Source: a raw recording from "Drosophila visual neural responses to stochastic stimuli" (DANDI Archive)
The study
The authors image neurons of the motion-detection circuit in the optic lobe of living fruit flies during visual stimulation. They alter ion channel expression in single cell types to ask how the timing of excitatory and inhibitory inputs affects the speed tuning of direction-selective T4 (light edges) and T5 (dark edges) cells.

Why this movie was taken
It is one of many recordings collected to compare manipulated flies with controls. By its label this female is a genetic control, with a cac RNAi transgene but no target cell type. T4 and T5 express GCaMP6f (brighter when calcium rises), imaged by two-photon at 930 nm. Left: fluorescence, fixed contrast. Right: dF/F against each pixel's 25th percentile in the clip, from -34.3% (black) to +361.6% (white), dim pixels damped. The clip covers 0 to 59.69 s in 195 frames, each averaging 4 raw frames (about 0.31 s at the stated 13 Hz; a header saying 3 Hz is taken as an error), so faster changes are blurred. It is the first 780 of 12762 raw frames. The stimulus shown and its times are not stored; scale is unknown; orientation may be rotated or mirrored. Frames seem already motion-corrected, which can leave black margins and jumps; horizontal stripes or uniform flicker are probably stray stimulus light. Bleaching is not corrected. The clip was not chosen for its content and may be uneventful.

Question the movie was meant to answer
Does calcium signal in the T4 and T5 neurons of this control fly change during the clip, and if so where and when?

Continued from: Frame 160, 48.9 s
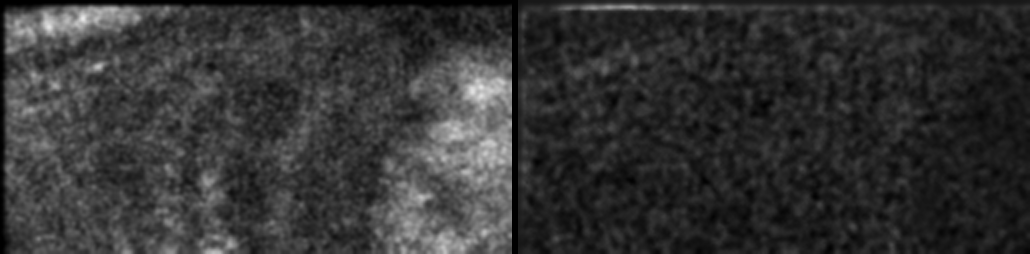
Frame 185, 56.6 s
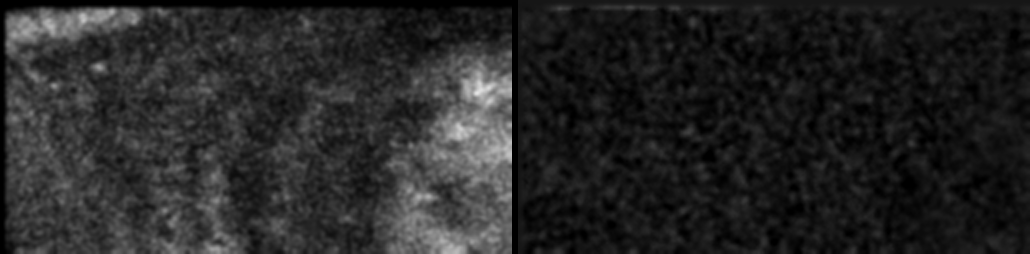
The T4 and T5 population returns to rest after the fourth response, and no group shows a sustained or repeated calcium rise in the frames through 56.6 s, although a very brief one could have been missed. The long oblique process is the last to go: fine parallel strands still show in GCaMP6f fluorescence at 50.2 s and are lost by 51.4 s. Their dF/F falls steeply at first, then stays slightly above the flanking tissue until about 50.8 s. They outlast the three-limbed process by about two seconds. A slow tail after a strong rise suits gradual calcium clearance in these neurites, although resting indicator or a small focus change could add to it.

The stray screen light falls back to its starting level by about 50.5 s, so the cells now rest before a dark and probably unchanging screen.

At 52.9 s the small bright spot disappears while a neighbouring spot nearer the field's border brightens. By 55.4 s this reverses, as the margin shifts and the curved bands change clarity, which suits tissue movement and focus drift better than activity.

The quiet again fits the roughly 12 s cycle, which would bring a fifth response at about 58 s, just before the clip ends.

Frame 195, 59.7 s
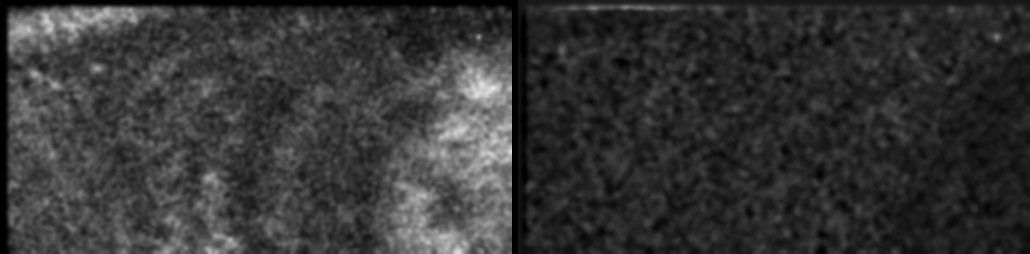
The T4 and T5 population stays at rest to the end of the clip: no group of processes shows a clear calcium rise by 59.7 s. The fifth response I expected at about 58 s has not appeared, but this does not yet break the cycle. The stray screen light starts to rise again only at about 58.2 s and is still climbing when the clip ends. Before the first response, clear local activity came about two and a half seconds after such a rise began, so a matching response here would fall after the last frame. Two other control flies of the same label show activity at nearly the same times as this fly's four responses, and both show new local activity at their last frame, 59.7 s. A shared stimulus programme is therefore the likely clock, and this fly's fifth response was probably cut off.

Faint strands seen in GCaMP6f fluorescence at about 57 to 58.5 s run steeply across the course of the earlier oblique process and were already visible in the opening quiet period, so they are different processes at rest. The oblique process itself shows no return. The small bright spot is sharp again at times and fades at others, another sign of drift. One tiny point above the dense mass at 59.7 s is too brief to count as activity.

Overall, this control shows four brief, local calcium responses separated by rest.

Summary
T4 and T5 cells compare excitatory and inhibitory inputs from neighbouring points in visual space. Known work shows that preferred motion depolarises them and lets calcium in, which GCaMP6f reports. Here the population was mostly quiet, with four brief, local responses. At about 9–13 s, activity passed between groups of processes from near the tissue edge inward, away from the dense mass, while a weaker zone beside the mass advanced in parallel. At 23.1–25.5 s, an oblique row lit up, then narrowed to a group that retraced almost the same inward course at the same pace. At 33.5–36 s, one small group gave way to two rows; one branch then moved toward the edge and another deeper. At 46.5–48.3 s, a wedge-shaped group led and activity moved toward the edge. Each response mostly cleared within about a second of its last peak, probably through repolarisation and calcium removal. Stray screen light rose around the first and third responses and fell around the second and fourth, so edges of alternating contrast are the likely cause. The dense mass showed no comparable rise.

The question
Yes: calcium signal changes, in small groups of processes between the tissue edge and the middle of the field, with weaker activity toward the dense mass. The clearest frames are 11.4–12.9, 23.7–25.2, 33.5–35.7 and 46.5–48.0 s; those at 0–7.7, 14.5–20.9, 28.0, 43.4 and 51.4–57.5 s show rest. The answer is clear for the occurrence and timing of signal changes. The cause is well supported but indirect: two other control flies of the same label responded at nearly the same times, which points to a shared stimulus, though no stimulus log confirms it. Handover and decay in place favour calcium, but brief displacement and focus drift accompanied several episodes and may explain some single foci. The uniform dF/F plateaus at about 13–21 and 38–46 s are screen light, not calcium. The movie cannot separate T4 from T5 by label, name layers, show direction selectivity, or compare this fly with manipulated ones.

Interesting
First, active groups hand over to neighbours, inward in the first two episodes but toward the edge in one branch of the third and in the fourth. This could be motion crossing a retinotopic map in different directions. I am fairly sure of the handovers and moderately sure that stimulus motion causes them. Aligning many repeats to stimulus direction and mapping receptive fields would test it.

Second, responses followed the stray light, rising around the first and third and falling around the second and fourth. T4 cells respond to brightness increments and T5 cells to decrements [PMC5582866], so the two types may have alternated. A long oblique process was active only in the second and fourth responses, as a dark-edge pathway might be. Confidence is moderate for alternating contrast and low for cell type. The stimulus log and single-type drivers would test it. No fifth response is missing yet, because its light rise began only about 1.5 s before the clip ended; the remaining 11,982 raw frames would show it.

Third, the dense GCaMP6f mass stayed without comparable dF/F rises while nearby processes saturated the display. It may hold cell bodies or unstimulated neurites, or its high baseline may hide small changes. I am fairly sure of the contrast, not its cause. An anatomical stack and full-field motion in several directions would distinguish these.

